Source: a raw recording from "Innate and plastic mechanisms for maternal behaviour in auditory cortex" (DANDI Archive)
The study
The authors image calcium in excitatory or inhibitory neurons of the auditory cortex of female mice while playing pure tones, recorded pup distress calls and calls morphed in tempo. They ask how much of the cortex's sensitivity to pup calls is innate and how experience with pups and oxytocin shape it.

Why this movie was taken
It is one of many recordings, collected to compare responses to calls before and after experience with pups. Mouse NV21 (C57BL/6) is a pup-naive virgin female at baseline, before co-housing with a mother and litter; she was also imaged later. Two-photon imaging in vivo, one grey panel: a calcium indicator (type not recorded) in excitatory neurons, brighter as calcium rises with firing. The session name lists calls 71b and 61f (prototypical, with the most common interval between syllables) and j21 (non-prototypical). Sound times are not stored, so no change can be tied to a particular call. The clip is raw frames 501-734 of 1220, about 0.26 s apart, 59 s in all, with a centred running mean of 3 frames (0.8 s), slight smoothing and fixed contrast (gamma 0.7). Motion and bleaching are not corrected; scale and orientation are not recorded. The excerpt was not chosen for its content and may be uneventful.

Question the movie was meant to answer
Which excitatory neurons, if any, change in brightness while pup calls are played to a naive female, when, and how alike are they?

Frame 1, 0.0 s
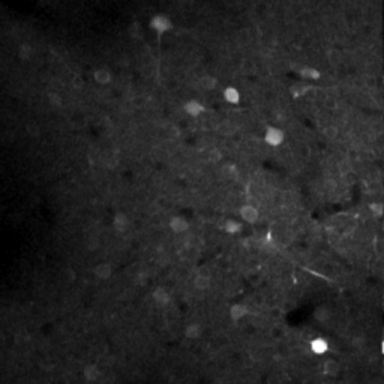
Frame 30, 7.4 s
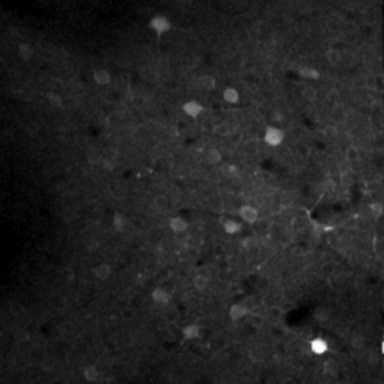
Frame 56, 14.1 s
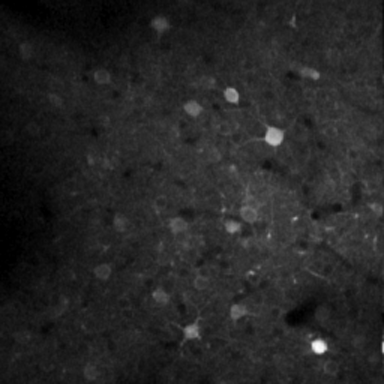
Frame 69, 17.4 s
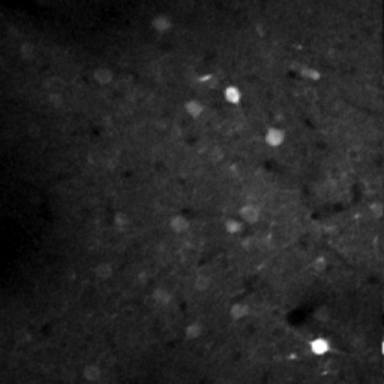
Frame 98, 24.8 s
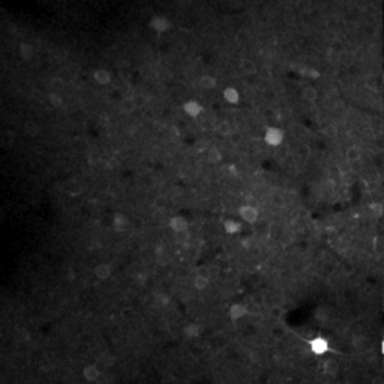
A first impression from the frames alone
Recurrence times of the shared neurite ensemble fall near multiples of about seven seconds. Seen: overlapping neurites are lit at the start, near 14 to 15 s, near 28.7 s, more weakly near 34.6 s, and near 55.6 s. These times lie close to 0, 2, 4, 5 and 8 steps of roughly seven seconds. Background: sounds were played but their times are not stored. Inference: a stimulus interval, with responses on only some trials, would give such a pattern; so could slow spontaneous network events or chance, since the spacing was noticed after the fact and few events are available. If it is trial-locked, part of the missing sound timing might be recoverable from the ensemble itself.

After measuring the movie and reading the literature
Flashing dendrites recur, but keep no seven-second beat
A set of fine branches in a mouse's auditory cortex flashes together again and again, quite possibly because they belong to one neuron, but the apparent seven-second rhythm cannot be told from chance and does not reappear in a second recording of the same spot.

Two tests that would decide this could not be run: event detection over all 1220 frames, and comparison with the real sound interval. The clip holds 232 frames, the record gives no interval, and the paper was not accessible. What follows is a test of the spacing in the excerpt and one companion recording.

The question is whether fine processes flashing in the naive auditory cortex betray the hidden timetable of the pup calls. The flashing is real. Patches chosen from two events alone light again at all three held-out named times, 7/7, 6/7 and 7/7, and never in quiet stretches. A second recording of the same field, aligned at r = 0.96, shows the same set twice: 7/7, then 6/7 in its last frame. Seven random patches there never exceed three together. The 34.6 s event alone overlaps a 3.5-pixel displacement.

What flashes may be one neuron. The patches are nearly all-or-none and uncorrelated between events (0.05 in this movie, 0.00 in the second), as branches of single layer 5 neurons behave in visual cortex (PMC6974354). No arbor was traced, branch amplitudes vary, and the star-shaped cell rises in three of four testable events, the edge cell in two of four. Neither rises at the testable event in the second recording. A few coupled cells remain possible.

The seven-second rhythm is not supported. The named events fit 6.95 s per step with residuals up to 0.57 s, and at a fixed 7 s that looks unlikely by chance (p = 0.002-0.009). But 7 s was chosen from those events, and a weaker flash at 3.1 s, 0.44 of a step, was left out. The first onset precedes the clip. Four of nine expected beats are empty. Scanning periods, random times do as well: p = 0.14-0.25 without the 3.1 s flash, 0.67-0.79 with it. The second recording's only interval is 46.35 s, or 6.62 steps. A period of 6.72 s would fit both recordings, at p = 0.10-0.26 when scanned broadly and 0.025 if confined near 7 s. Six movies on a shared frame clock show no common period (7 s p = 0.62, global p = 0.20).

Recording lengths would suit 10.24 s trials; that is inference, and neither neurites nor pooled population lock to it, though the second recording alone hints at it. Averaging smears onsets by one frame and cannot create the recurrence; the short excerpt makes a chance fit easy. The simplest account is irregular, sparse firing and a spacing noticed afterwards. Whether sounds drive it is untested.

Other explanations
1) Sound-locked at ~7 s with missed trials (~5%). For and against as above. Sound-evoked firing at irregular intervals is not excluded.
2) Sounds at another interval (~10%). Lead, inferred: lengths 1220 and 2020 equal 20+40x30 and 20+40x50 frames (10.24 s). For: 5.12 s gives p=0.017-0.084 for the neurites, uncorrected; recording 750 alone has significant activity power near 38-40 frames (p<0.01 at 10.24 s in one of two traces, global p=0.04). Against: neurites at 10.24 s p=0.10-0.63; six-movie population p=0.43 and 0.47.
3) Slow spontaneous network rhythm (~5%). Against: main-movie traces show nothing at 7 s. For: mouse NV37's mean trace peaks at 7.0 s, p=0.03 pointwise, but global p=0.70.
4) Several coupled cells (~40%, overlaps). For: star soma in 3 of 4 events, edge soma in 2 of 4. Against: neither at 13.1 s in 750; core stays all-or-none.
5) Motion or focus artefact (<3% for recurrence). Only the 34.6 s event overlaps a displacement.
6) Processing. The 3-frame running mean smears onsets by up to one frame (0.26 s), which cannot make recurrent patterns or a 7 s beat. Excerpting 232 of 1220 frames does matter: it cut the first event and left few events, which makes a chance fit easy. Fixed contrast cannot create co-activation.

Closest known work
Nearest, PMC6974354 (passages opened): tuft branches of single layer 5 neurons in awake mouse visual cortex show widespread, highly correlated calcium transients. Same: scattered branches flashing together. Differs: area, and branches there were traced to one cell. Left as new: nothing firm.
PMC6968873 (passages opened): spontaneous correlated activity in mouse auditory cortex, with a small stable core. Differs: somata; the passages give no 7 s timing.
PMC12685297 (passages opened): the same sound activates differing auditory cortical ensembles from trial to trial. Differs: known sound times.
PMC8387235 (passages opened): pup-call playback recorded by photometry and single units; no usable inter-call interval in the passages.
PMC8376248 (search abstract only): visual cortex ensembles stable over weeks.
Source PMC7677212: could not be opened.

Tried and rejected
The two deciding tests could not be run: the full 1220 frames are not supplied (232 per movie), and the sound interval is not in the record. Whole-field activity: dominated by unrelated cells, peaks also at 11, 16.6, 33, 40.7, 45.8 s; all peaks together R(7 s)=0.23. Trial clock of 20 or 40 frames on six movies: not significant. Shared 7 s clock across main and 750: R=0.36-0.52 at 7.0 s, p=0.18-0.38. One core patch dropped from the a check test because a bright soma contaminates it.

